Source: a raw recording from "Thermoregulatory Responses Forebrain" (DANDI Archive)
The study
The authors image the forebrain of head-fixed larval zebrafish by two-photon microscopy, one plane at a time, while a laser warms the fish in a randomly fluctuating wave and the tail is tracked, to study thermoregulatory responses.

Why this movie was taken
It is one of many recordings sampling planes and fish; nobody chose it for its content, and it may be uneventful. The larva is 7 days old (mitfa -/-; elavl3-H2B:GCaMP6s +/-; vglut2a-mCherry +/-). This is horizontal plane 25 of 30, dorsal forebrain; the field can include midbrain, autofluorescent skin and, at the sides, the eyes. Left: green, nuclear GCaMP6s in nearly all neurons, brightening slowly with activity; magenta, a still mean image of mCherry in glutamatergic neurons. Right: GCaMP6s rise above each pixel's 30th percentile, noise-scaled; speckle is photon noise, and edges can flash with fish or eye movement. 150 frames, 0-250 s, about 1.7 s apart, each averaging 4 raw frames, with smoothing in time and space. Pixels 1 µm; panels resized to 400 px. No motion or bleaching correction. Temperature: 27.5 °C at 0 s, 26.8 at 20 s, 28.0 at 64-68 s, 25.6 at 108 s, 28.0 at 144 s, 28.4 at 164 s, 26.7 at 200 s, 28.4 at 224 s, 27.3 at 248 s. Tail movement detected: 32 s.

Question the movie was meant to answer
Does neuronal GCaMP6s signal in this plane change with temperature or tail movement, and if so where and when?

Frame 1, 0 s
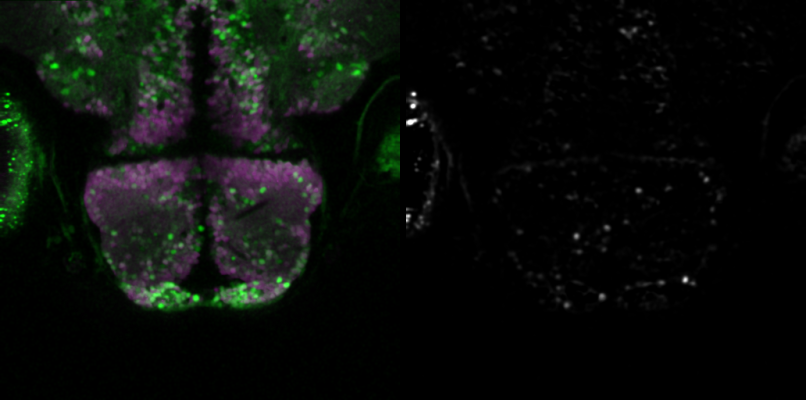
The forebrain of this 7-day-old larva, anterior toward the lower edge, shows two telencephalic lobes split by the midline, each with densely packed neurons around a nucleus-poor core that is probably neuropil. Bright nuclei at the front probably belong to the olfactory bulbs. Behind the dark transverse gap lie paired medial cell columns, probably habenula or dorsal thalamus, flanked by lateral lobes that may be tectum. vglut2a-mCherry marks many glutamatergic neurons along the posterior telencephalic rim and in the front of the medial columns; neurons without it need not be inhibitory.

When neurons fire, calcium enters and reaches the nucleus, where H2B-GCaMP6s brightens and then fades over seconds, so brief spiking is blurred. In other larval zebrafish work, skin warming excites trigeminal sensory neurons, whose signals reach hindbrain and forebrain circuits that shape swimming. Here the fluctuating heat tests whether these cells follow temperature, its change, or the tail movement.

At 27.5 °C, with no swim yet detected, activity is sparse: a few scattered telencephalic nuclei and a small posterior medial group exceed their own baseline, with no region-wide recruitment. The signal along the telencephalic edges and in the eye probably reflects small displacements. One time point cannot separate spontaneous from thermal activity.

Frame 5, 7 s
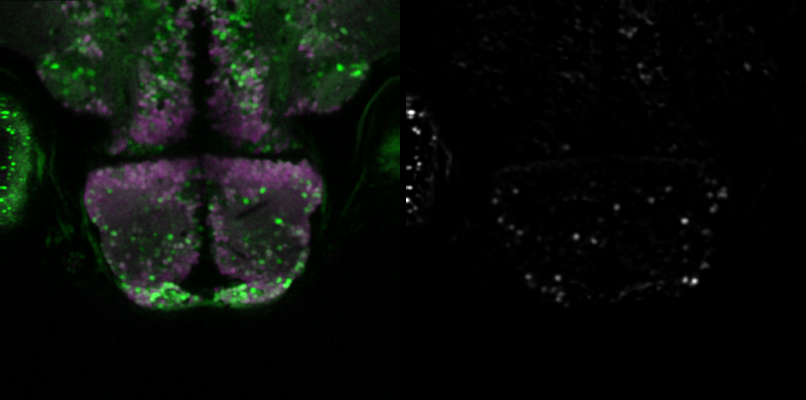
Individual telencephalic neurons are becoming active in turn, without the lobes being recruited as a whole. In the lobe away from the brightly dotted eye, one lateral nucleus climbs in H2B-GCaMP6s from about 3 s and is among the brightest by 7 s; a posterolateral nucleus and one just anterior to the lateral cell rise with it, more weakly, while a posterior nucleus near the midline, raised at 0 s, fades. Neighbouring nuclei staying put while these rise and fall argues for firing rather than tissue shift. The multi-second climb fits calcium building up in the nucleus during repeated spiking. Several nuclei along the lateral rims of both lobes also rise, but the lobes are settling by a few tenths of a micrometre over these seconds, so displacement could explain those. Behind the transverse gap, the column away from the dotted eye is weaker than at 0 s and neither column rises clearly above speckle.

No swim has been detected, and the fish is cooling, from 27.5 to about 27.0 °C, so the rising nuclei could be responding to cooling; ongoing network activity would look the same in a single passage. The rearranging dots in the eye probably reflect eye rotation rather than retinal activity.

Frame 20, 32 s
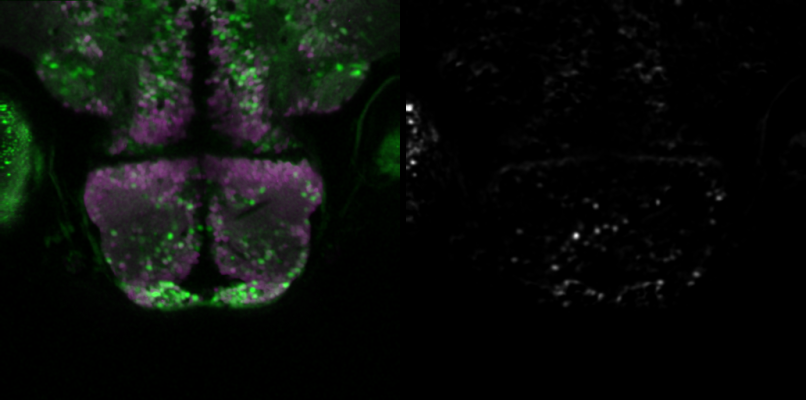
One telencephalic neuron holds high activity while its neighbours fall quiet. In the lobe beside the dotted eye, a nucleus nearer the midline, already raised at 7 s, brightens by 15 s and stays bright to 30 s. That plateau outlasts a single calcium transient, so the cell is probably firing repeatedly. It starts well before the swim and spans the cool point near 20 s; one passage cannot separate cooling sensitivity from spontaneous activity. The lateral nucleus in the other lobe falls to about half its peak by 15 s, holds that level through the 26.8 °C low and is gone by 25 s as the fish rewarms, so its activity so far lies within the cool phase.

At 32 s the fish swims, and the telencephalon moves by nearly a micrometre. More medial nuclei in the same lobe now exceed baseline, but the telencephalic edges flash, the eye pattern changes and speckle rises throughout, so tissue displacement could explain much of this. Lasting brightness after the tissue settles would favour firing.

Rim nuclei in both lobes rise together at 20 s and dim by 23 s, a synchrony that displacement could produce as easily as firing.

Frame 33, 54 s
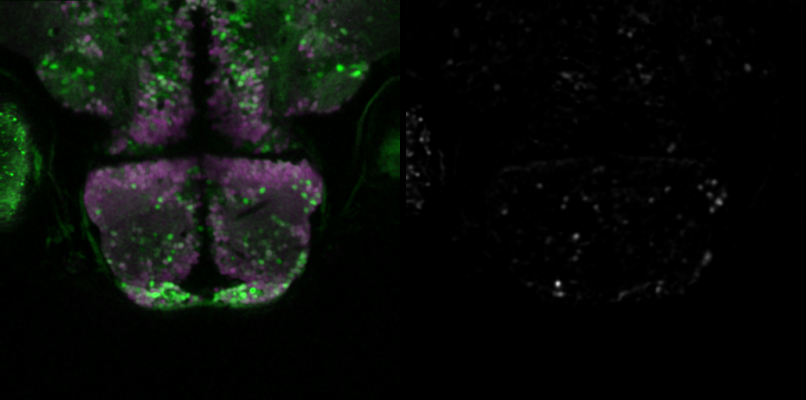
Medial telencephalic neurons are brighter after the swim, and as they fade a posterolateral group appears opposite; the first step is hard to separate from tissue movement. In the lobe beside the dotted eye, several medial nuclei stay raised through 35 s and two peak near 39 s, with a medial nucleus opposite; most fade by 47-50 s. Peaks at different times suggest some real firing, perhaps movement-related. However, the lobes remain displaced by about half of their swim-time shift until about 50 s, and the front edge and far eye are brightest at 37-40 s, so outlasting the swim is not outlasting the displacement. The plateau nucleus dips at 37 s, peaks again near 44 s and dims by 54 s; its dip may be displacement rather than a pause in firing.

As the edges quieten, neighbouring nuclei in the posterolateral corner of the opposite lobe brighten by 50 s and persist to 54 s, so displacement is a less likely cause. Single nuclei near the posterior and lateral rim of the first lobe also rise at 47-50 s. The fish is cooling slightly, from 27.9 °C at 40-44 s to about 27.6 °C, so the corner group is not responding to warming; a mild cooling response, delayed post-swim activity or a spontaneous bout all fit. Behind the transverse gap, no region-wide response emerges.

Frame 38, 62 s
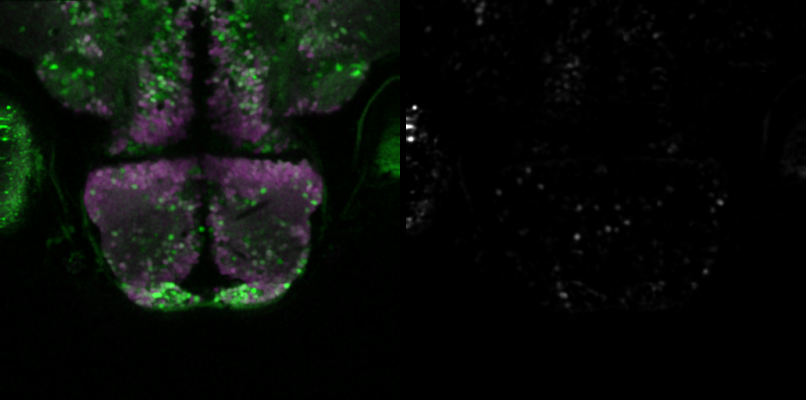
The posterolateral neurons in the lobe away from the dotted eye are winding down: most of the nuclei that brightened by 50 s dim between 55 and 60 s, leaving one moderately raised at 62 s. A decline over several seconds fits calcium clearing from the nucleus, and H2B-GCaMP6s reports it late, after firing has already slowed. The group brightened while the fish cooled from 27.9 °C and dims as it turns back upward from 27.5 °C at 56 s, so activity tied to mild cooling is possible; a delayed swim effect or a spontaneous bout remain equally open.

In the opposite lobe, an anterior nucleus also fades by 60 s, a posterior one peaks around 57-59 s, and a medial one stays active throughout. This staggered timing suggests sparse ongoing activity rather than a common thermal drive. Both eyes change from about 57-60 s, and although the telencephalic edges stay quiet, the lobes slide sideways by roughly half a micrometre between 55 and 61 s, so eye rotation probably drags the brain slightly. Behind the gap, the medial column on the dotted-eye side rises by about 10% between 50 and 62 s during that slide, so displacement may explain part of it.

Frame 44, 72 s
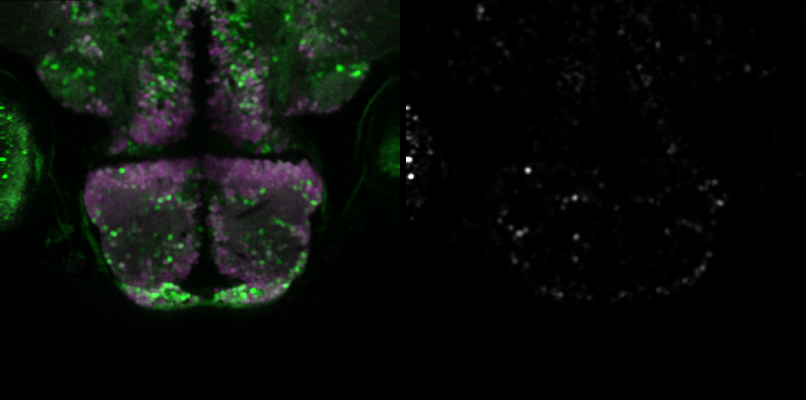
Around the 28.0 °C peak, single telencephalic neurons fire in sequence rather than together. In the lobe beside the dotted eye, a medial nucleus already raised at 62 s brightens to a maximum near 67 s, then dims by 72 s. In the opposite lobe, a nucleus peaks at 65-70 s and fades. Calcium probably builds in each nucleus during its own bout of spiking. The medial peak coincides with maximal warmth, but the same cell held its earlier plateau through the 26.8 °C low, so it does not simply follow heat.

A second set rises as the temperature drops from 28.0 to 27.5 °C between 68 and 72 s. A lateral cluster beside the dotted eye starts at 67 s, a posterior nucleus and one nearer the midline climb sharply at 69-70 s, and the lateral nucleus opposite, active in the first cooling, begins to brighten again by 72 s. These risers are less certain, because from 69-70 s both eyes change, the posterior edge signal fades, the lateral and anterior rims light up, and the lobes slide by about half a micrometre without a detected swim. Behind the gap, the weak medial column signal subsides, giving no sign of sustained warm activity there.

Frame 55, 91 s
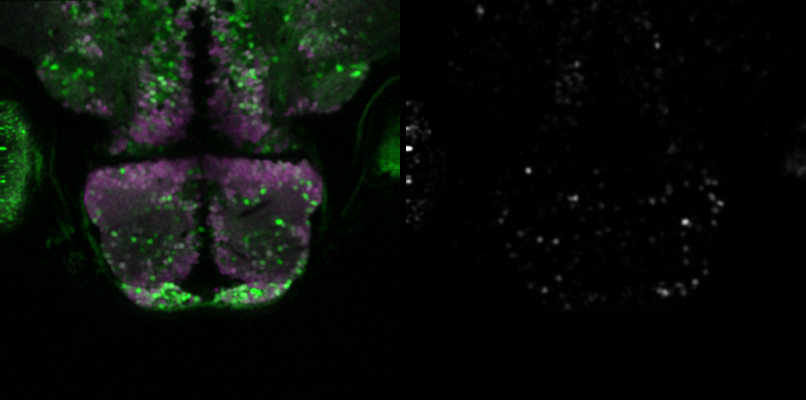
Scattered telencephalic bouts give way, at 87-91 s, to a small set of neurons in both lobes brightening together as the fish cools from 27.8 to 26.9 °C. In the lobe away from the dotted eye, the lateral nucleus peaks at 76 s during the 27.5 °C dip, falls back as the fish rewarms to 27.8 °C at 80-84 s, then climbs to its brightest so far at 91 s. With it rise a nucleus just anterior, a posterolateral one and, in the other lobe, two mid-lobe nuclei. That this cell was also active in the first cooling makes sensitivity to falling temperature a real candidate.

Other cells follow their own course. At the front of the lobe beside the dotted eye, a probable olfactory bulb neuron peaks near 79 s and is faint by 84 s, when a medial neuron briefly brightens; an anterolateral neuron opposite is bright at 84-87 s. Posterolateral nuclei strengthen again at 87-91 s, in cooling as near 50 s. Behind the gap, the medial column on the dotted-eye side is modestly raised at 77-79 s and again near 91 s, barely above speckle.

Both eyes change strongly at 91 s, and the posterior nucleus that rose at 69-70 s returns then after fading by 81 s, so slight displacement may add to the joint rise.

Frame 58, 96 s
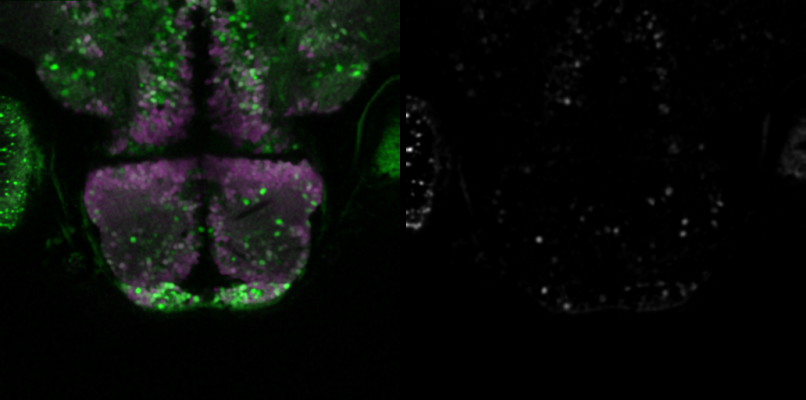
The cooling-phase neurons partly subside as the temperature pauses at 26.8 °C, while telencephalic firing stays sparse. In the lobe away from the dotted eye, the lateral neuron and the posterolateral group dim between 91 and 96 s, and so does one of the two mid-lobe nuclei opposite, as expected when spiking slows and nuclear calcium clears. Fading while the fish is still cool would fit cells that respond to the fall in temperature more than to cold itself. The set does not move as one: a nucleus just anterior to the lateral one brightens by 94 s, the second mid-lobe nucleus opposite keeps climbing, and a pair farther posteromedially also rises.

In the medial columns behind the gap, more nuclei exceed baseline by 94-96 s, including one at the anterior end of the group on the dotted-eye side, but the columns as a whole are past their level at 89-92 s, so no build-up with cooling is established.

Some of this turnover is doubtful: between 92 and 94 s both eyes change, skin outlines and the anterior rim appear, and the posterior nucleus that returned at 91 s fades. With no swim detected, a slight shift, perhaps in depth, may move nuclei through the imaging plane.

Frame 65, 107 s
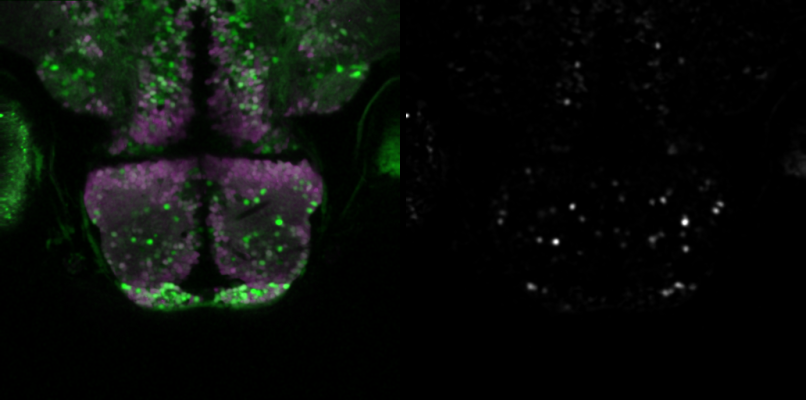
The same small set of telencephalic neurons that brightened together at 91 s becomes strongly active in both lobes as cooling resumes and the fish drops from 26.8 to 25.6 °C. In the lobe away from the dotted eye, the lateral nucleus climbs steadily from 97-99 s to its brightest at 106-107 s, with the posterolateral nucleus and the ones just anterior to it. In the opposite lobe, a mid-lobe nucleus that had flickered at 91 s relights at about 99 s and reaches its peak at 106-107 s, its more lateral neighbour peaks at 102-104 s, and a posteromedial nucleus rises from 102-104 s. These rises in stationary nuclei over several seconds favour repeated spiking, and their return, bilaterally and more strongly in the steeper fall, makes cooling the likeliest drive. Many neighbours stay quiet, so this is a sparse response.

The posterolateral group strengthens again from 104 s; its bouts so far fall in cooling or cold. The eyes and anterior rim change too, so the rim and olfactory bulb changes may include displacement.

The medial columns do not build further; a few nuclei brighten while others dim, so they show no clear cooling response.

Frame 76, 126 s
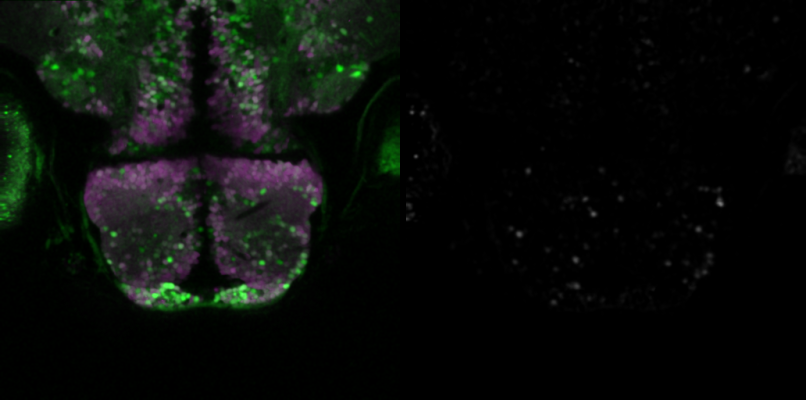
The cooling-activated telencephalic neurons fall silent while the fish is still cold. In the lobe beside the dotted eye the brightest cell is already much dimmer by 111 s; the lateral cell opposite holds until 111 s and is faint by 114 s, and the other members in both lobes fade with them. Both lobes are quiet by 117-119 s, although the temperature has only edged up from 25.6 to 26.1 °C and stays there until about 122 s. The loss, halving in roughly 3 s, is compatible with nuclear calcium clearing once firing stops. These cells therefore probably report falling temperature rather than cold, either through adaptation or because the drop has ended. Skin outlines and some frontal nuclei change after 111 s, so a slight shift may add to the loss, but the tissue's position at 116 s is close to that at 107-111 s, which argues against movement as the main cause.

A posterolateral neuron away from the dotted eye stays raised to 126 s, and a medial column neuron on the dotted-eye side remains active until about 119 s, so neither follows the set. By 122-126 s, as warming begins, scattered neurons beside the dotted eye, one lateral and others medial, rise modestly. Warming has not yet recruited either lobe as a whole.

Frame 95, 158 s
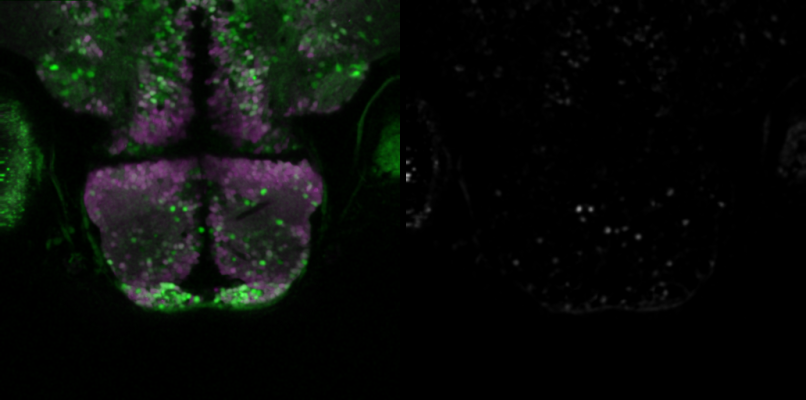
A bilateral group of posterior and medial telencephalic neurons switches on as the fish rewarms from 26.0 to 28.0 °C. Between 126 and 134 s, nuclei along the inner border of the vglut2a-rich rim and nearer the midline brighten in both lobes, most peaking near 133 s during the steepest warming. Beside the dotted eye, one posteromedial nucleus climbs sharply between 131 and 136 s and holds to 148 s, so it probably spikes repeatedly through the 28.0 °C peak at 144 s. It dims at 153-154 s, when the fish dips to 27.4 °C, and partly recovers by 158 s as warming resumes. The neurons active in cooling are silent throughout the warming, but the lateral nucleus opposite and one mid-lobe nucleus beside the dotted eye light briefly at 153-156 s, in that dip. Warming thus favours a sparse set of cells rather than the telencephalon as a whole; the posterolateral neuron opposite fades.

Behind the gap, more nuclei in both columns exceed baseline from 136 s. The dotted-eye side stays modestly raised to 156 s, while the other side declines after about 151 s. Skin outlines and the anterior rim strengthen from 148 s, so drift may contribute there. No swim accounts for these changes.

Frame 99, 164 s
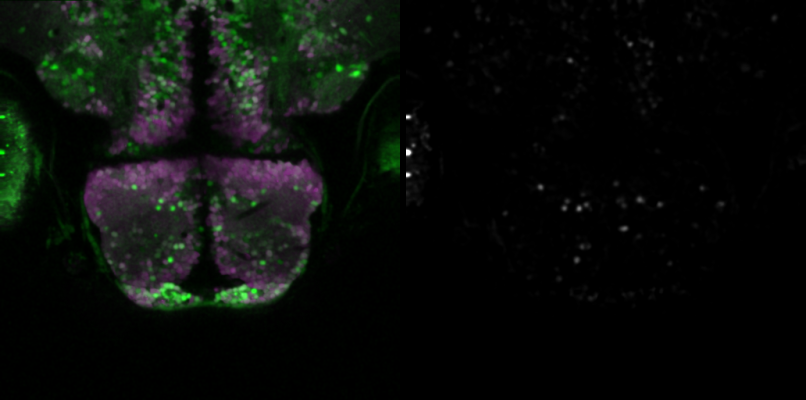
As the fish reaches its 28.4 °C peak, the posterior telencephalic neurons that brightened in the previous warming become active again. In the lobe beside the dotted eye, one nucleus at the inner border of the vglut2a-rich rim was faint at 159 s, brightens sharply by 161 s and stays bright. Two neighbours of the posteromedial nucleus strengthen over the same seconds while it remains bright, and a more anterior pair also rises. Opposite, a posterior nucleus peaks at 163-164 s, others nearer the midline are raised by 164 s, and the midline nucleus bright at 158 s fades. The brief lighting of the lateral nucleus at 154 s is over, and the cooling-active cells are silent.

Several of these nuclei also rose, more weakly, around 45-50 and 69-70 s, and strongly near 133 s, so recruitment by warming is now the likeliest reading. The skin and anterior rim signals fade as the cluster appears, so a slight depth shift may contribute, but the sustained, bilateral rise of the same nuclei favours spiking.

The medial columns do not build together: the dotted-eye side weakens while the opposite side, low at 160 s, recovers modestly by 163-164 s.

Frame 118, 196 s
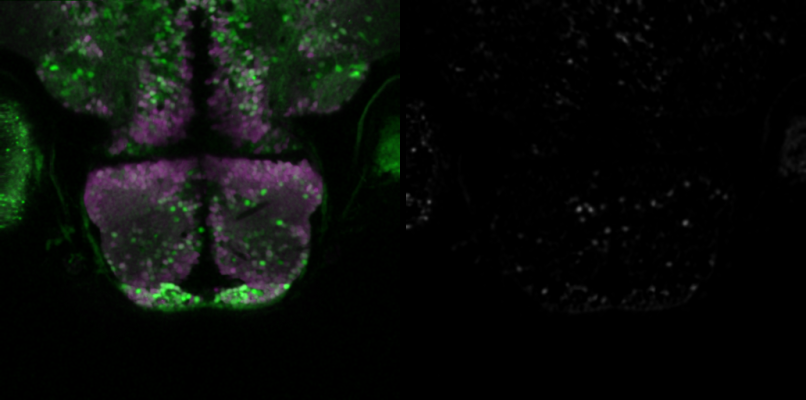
After the 28.4 °C peak the two temperature-linked sets trade places with each small swing. The posterior cluster fades by 171-174 s as the fish cools to 27.7 °C, returns at 178-181 s at 28.1 °C, and fades again by 186-188 s at 27.6 °C. The lateral nucleus in the lobe away from the dotted eye does the reverse: it is bright at 172-174 and 185-190 s and gives way to a faint streak at 181 s. Opposite timing across two swings argues for warming and cooling drives; a small depth change could mimic part of this, because the streak and the nucleus overlap.

Between these, at 166-173 s, two anterolateral nuclei beside the dotted eye and a row along the opposite rim brighten strongly, then mostly fade. The far eye's signal is at a low then, and this margin did not light at earlier warm peaks, so displacement is as likely as a warm response.

Posterolateral neurons away from the dotted eye are active at 169-186 s and decline by 191-196 s; having been active in warm and cool phases alike, they do not follow temperature. Near-midline neurons beside the dotted eye strengthen by 191-196 s, just after another brief 28.0 °C rise. One medial column neuron there stays raised from 164 to 191 s, so it does not follow temperature closely.

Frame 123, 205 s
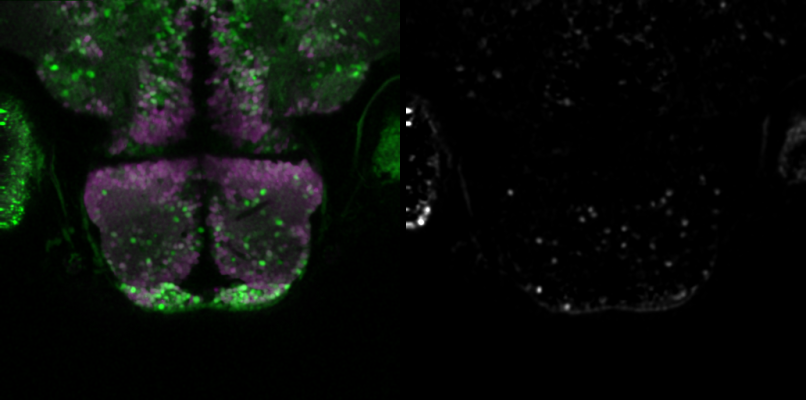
The sparse cooling-active set lights again in both lobes as the fish drops from 28.0 to 26.7 °C. In the lobe away from the dotted eye, the lateral nucleus climbs from 196 s and is brightest at 198-201 s, together with the nucleus just anterior, the posterolateral one and two more posterior cells; beside the dotted eye, the same mid-lobe nuclei and the posteromedial one that lit at 107 s rise at 200-203 s. Most dim by 205 s as warming begins. They stay in place while nearby nuclei change little, so spiking is likelier than a shift. The response is smaller than in the deeper fall to 25.6 °C, yet stronger than in the gradual drift to a similar temperature near 20 s, so the speed and size of the drop seem to matter more than the temperature reached.

The warm-active posterior cells are quiet at the low, and the near-midline group beside the dotted eye weakens, while a posterolateral nucleus there rises by 203 s. The anterolateral nuclei brightening at 203-205 s are less certain, because the eyes and skin outlines change then too. The medial columns show no shared response to the low.

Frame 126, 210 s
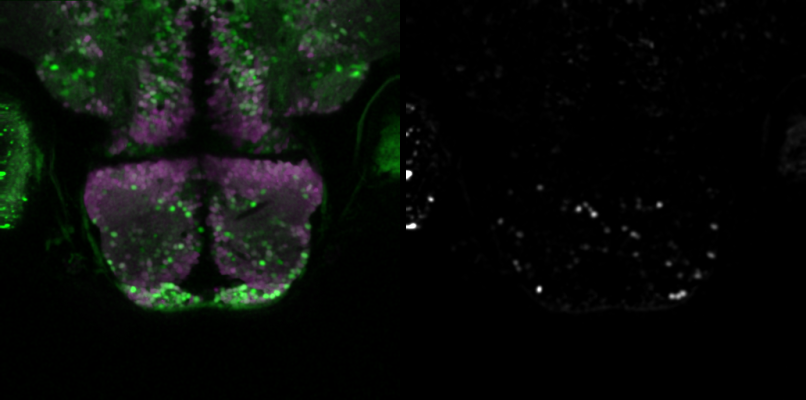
Near-midline telencephalic neurons beside the dotted eye resume activity as the fish rewarms from 26.7 to 27.8 °C, while the cooling-active set goes silent in both lobes. The near-midline group, weakest around 203 s, strengthens by 208 s and stays raised, probably through renewed spiking, and other warm-active posterior nuclei rise with it by 210 s. In the lobe away from the dotted eye the lateral nucleus is gone by 208 s, leaving only the faint streak seen at 181 s, and its partners opposite fade over the same seconds, which fits calcium clearing once cooling ends. Shared timing with both eyes and with fading skin outlines means a small depth shift may sharpen the exchange, but the lateral cell has now dimmed in every rewarming, with and without such signs.

An anterolateral nucleus beside the dotted eye stays bright while the skin outline fades, making firing likelier there. Nuclei along the opposite lobe's anterolateral margin light up by 210 s, as at 169 s; displacement could explain both, so a warm response at the margin remains unproven. The medial columns show no shared recruitment.

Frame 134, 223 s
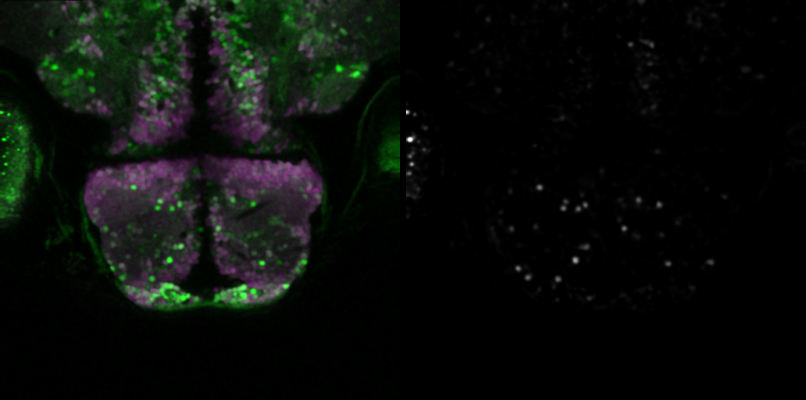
Much of the telencephalic exchange here follows a small thermal swing, a dip to 27.2 °C at 216 s and then warming to 28.4 °C, although tissue movement overlaps with it. In the lobe away from the dotted eye, the lateral streak gives way to a bright nucleus at 215-218 s, and a mid-lobe nucleus opposite lights with it; both are gone by 221 s. Over 218-223 s the warm-active posterior nuclei brighten in both lobes. Of two posterolateral nuclei beside the dotted eye, one is bright in the dip and the other in the warming, which could be opposite tuning. The anterior rim and both eyes also change at 216-222 s without a detected swim, and the bright margin opposite dims, so this one exchange could be partly a depth shift. The lateral nucleus behaved the same way in earlier dips when the rim was quiet, as at 76, 172 and 186 s, which favours cooling.

Some neurons do not follow the swing. The anterolateral nucleus beside the dotted eye fades from 211 s and is gone by 221 s, as calcium clearance after firing would predict. A near-midline nucleus opposite rises by 215 s and stays raised to 223 s.

The medial column away from the dotted eye is only modestly raised by 223 s, barely above speckle.

